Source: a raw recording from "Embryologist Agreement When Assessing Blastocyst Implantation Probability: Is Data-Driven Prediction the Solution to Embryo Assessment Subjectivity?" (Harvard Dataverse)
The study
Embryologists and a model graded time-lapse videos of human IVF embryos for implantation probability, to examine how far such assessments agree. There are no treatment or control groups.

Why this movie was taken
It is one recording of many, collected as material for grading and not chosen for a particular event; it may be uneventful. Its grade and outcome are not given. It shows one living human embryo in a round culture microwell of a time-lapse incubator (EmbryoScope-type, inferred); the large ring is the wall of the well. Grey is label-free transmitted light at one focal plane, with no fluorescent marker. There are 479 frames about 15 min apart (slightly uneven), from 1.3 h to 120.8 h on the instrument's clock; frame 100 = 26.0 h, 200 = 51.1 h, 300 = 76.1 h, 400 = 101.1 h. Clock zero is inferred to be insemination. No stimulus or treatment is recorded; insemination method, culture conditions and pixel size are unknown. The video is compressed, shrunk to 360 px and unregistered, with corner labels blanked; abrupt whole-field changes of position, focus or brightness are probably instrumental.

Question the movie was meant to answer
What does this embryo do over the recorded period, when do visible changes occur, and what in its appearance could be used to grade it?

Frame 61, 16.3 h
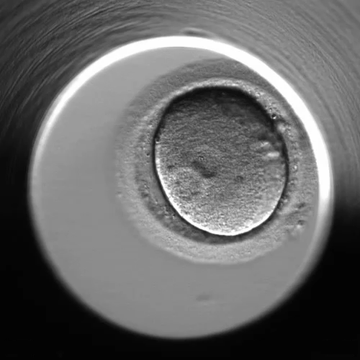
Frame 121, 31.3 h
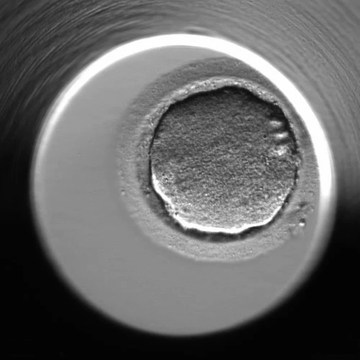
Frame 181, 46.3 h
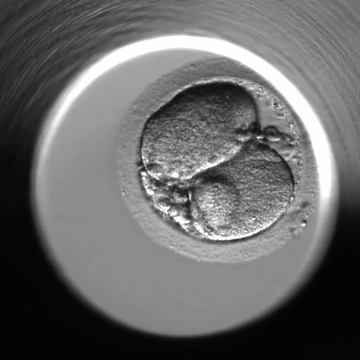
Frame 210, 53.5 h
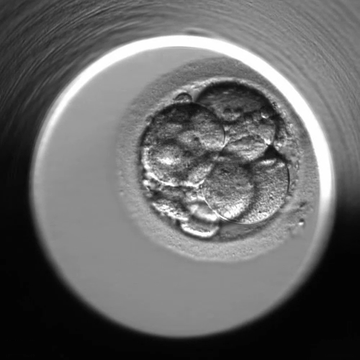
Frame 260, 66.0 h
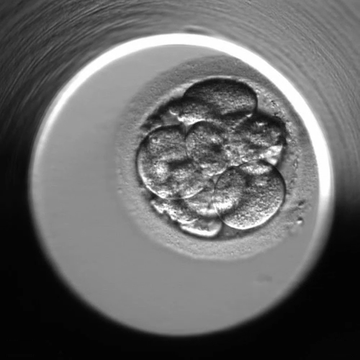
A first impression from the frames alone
Extra lobes after first cleavage merge back into two cells: possible reverse cleavage or failed extra furrows. Seen: after first cleavage (33.3-33.8 h), the 35.3 h frame shows an upper lobe with an internal cleft, a separate left lobe and a lower crescent, so three or more cell-sized outlines. By 38.8 h there are two smooth, stacked cells, and by 45.5 h two clean cells side by side. Known: human zygotes can attempt multipolar cleavage, and daughters can re-fuse or furrows regress, which can leave binucleate or chromosomally abnormal cells. Inference: this may be a reversed extra division and not simple restlessness. It could explain the long two-cell stage, because a cell with failed cytokinesis may wait or carry two nuclei. The embryo still made a blastocyst, which makes the episode useful for grading.

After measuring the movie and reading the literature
Two rolling cells briefly look like three
After its first division this human embryo seems to have three or more cells for about two hours, which is best explained, though not proven from one focal plane, by two moving, overlapping cells, one of them briefly folded or squeezed into two lobes.

The first reader saw three or more cell-sized outlines after first cleavage and asked whether an extra division had been reversed. The outlines are real in this one movie. The tests that would settle cell number (other focal planes, a membrane dye, nuclear counts) cannot be run on it, and an automatic outline trace gave only partial support for my reading.

First cleavage is bipolar: the furrow is clear at frame 130, with two bodies and lower-left fragments at 131 (33.8 h). The bodies then shift around each other. By eye both notches between them move the same way; the trace confirmed one, moving from 185 to 261 degrees between 132 and 142, and did not confirm the other. At 139 (35.8 h) two bodies remain, the left about 117 by 112 px, near the 113 px expected for half of this zygote. The apparent middle cell at 141-149 looks like the lens where two translucent cells overlap, as in DMSN_953. Projection through one focal plane can therefore produce part of the appearance; frame jumps or averaging cannot.

One feature goes against simple overlap. At 132-133 a sharp edge splits the lower body into two lobes, as distinct as the border of the upper cell (gradient 0.195 and 0.140). One frame later it is at background. A cusp persists to about 138, with an indentation roughly opposite at 137-138. It may be a fold in a squeezed cell or a shallow furrow that regressed; the cause is untested. A smaller edge that appears and vanishes is seen in one of three other movies, RYUT_1198, with two cells before and after. A round inner outline at 127-130 remains unexplained.

Later events do not suggest reversal: both cells divide into two main cells by about 48 h, leaving four plus fragments. The two-cell stage is the longest of the four movies, 13.0 h, but another lasts 12.5 h. Binucleation is untested.

Such movement is described. In 966 human embryos it lasted 3.84 h on average; rolling with fragments occurred in 23.7%, and 66.4% of those made blastocysts. Here it settles after about 3.75 h. Reverse cleavage is itself well documented. The record does not mention the episode and the source paper was not found in open text.

Verdict: observation confirmed, reverse cleavage not supported (about 10%), a transient incomplete furrow not excluded (about 20%), low interest.

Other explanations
1) Transient incomplete extra furrow in the lower daughter, regressing by 35.8 h. For: strong edge in 2 frames, cusp and indentation over about 1.5 h. Against: arises 15-30 min after a bipolar furrow; later division is two plus two; a smaller similar edge occurs in RYUT_1198. About 20%.
2) True third cell re-fusing (reverse cleavage). For: cell-sized L lobe (83 x 85 px) at 132-133. Against: two bodies at 131, so separation and fusion within about 30-90 min; no continuous membrane shown; two plus two later. About 10%.
3) Large anucleate fragment or bleb re-absorbed. For: fragmentation present. Against: M continues as part of the outline of the half-zygote-sized cell. About 5%.
4) Stage or focus jump, duplicated or spliced frames: excluded by a check.

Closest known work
Nearest: PMC6521525 (opened). Blastomere movement after first cleavage in 966 human embryos: bouncing, wobbling (continuous shape change) or twist-and-crumble (rolling followed by fragments). Mean 3.84 h, 0.366 of the two-cell stage; twist-and-crumble 23.7%, of which 66.4% made blastocysts. Same: movement, distortion and fragments between t2 and t3, about 3.75 h here. Differs: the parts read do not mention apparent extra outlines. Left as new: at most a worked example of how movement can mimic a third cell.
PMC9356443 (opened): reverse cleavage (fusion or failed cytokinesis) in 25.9% of biopsied blastocysts, unrelated to ploidy, lower blastocyst quality. Differs: cell loss not shown here.
PMC5206428 (opened in passages): defines reverse cleavage (11.3%) and chaotic cleavage (multiple furrows, ruffling, 13.2%). Differs: first furrow here is bipolar.
PMC5484709 (opened in passages): failed cytokinesis in 1.6% of normally fertilised embryos; its blastomere fusion follows a mitotic cycle, here lobes rejoin within two hours.
PMC10488943, PMC11180787 (not opened): irregular cleavage and zygote-to-three-cell series.

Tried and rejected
Automatic outline and notch trace: useful for one notch only; it cut into the cell at 133 and 136-138, and notch counts varied from 1 to 4. Nuclear counts by averaging frames 143-181: none resolvable, only a blurred patch in the front cell, so binucleation is untested. M/L area trace not made, contours overlap. RYUT edge before frame 99 is contaminated by a neighbouring edge (x 155-158). OPHM band measure is noisy and rises again at 95-97. DMSN movement duration (6.5 h) is affected by resampled frames. 'Long two-cell stage' as evidence of failed cytokinesis: weak, since 13.0 h is only 0.5 h above DMSN and reverse-cleavage embryos had shorter second cycles in PMC9356443.

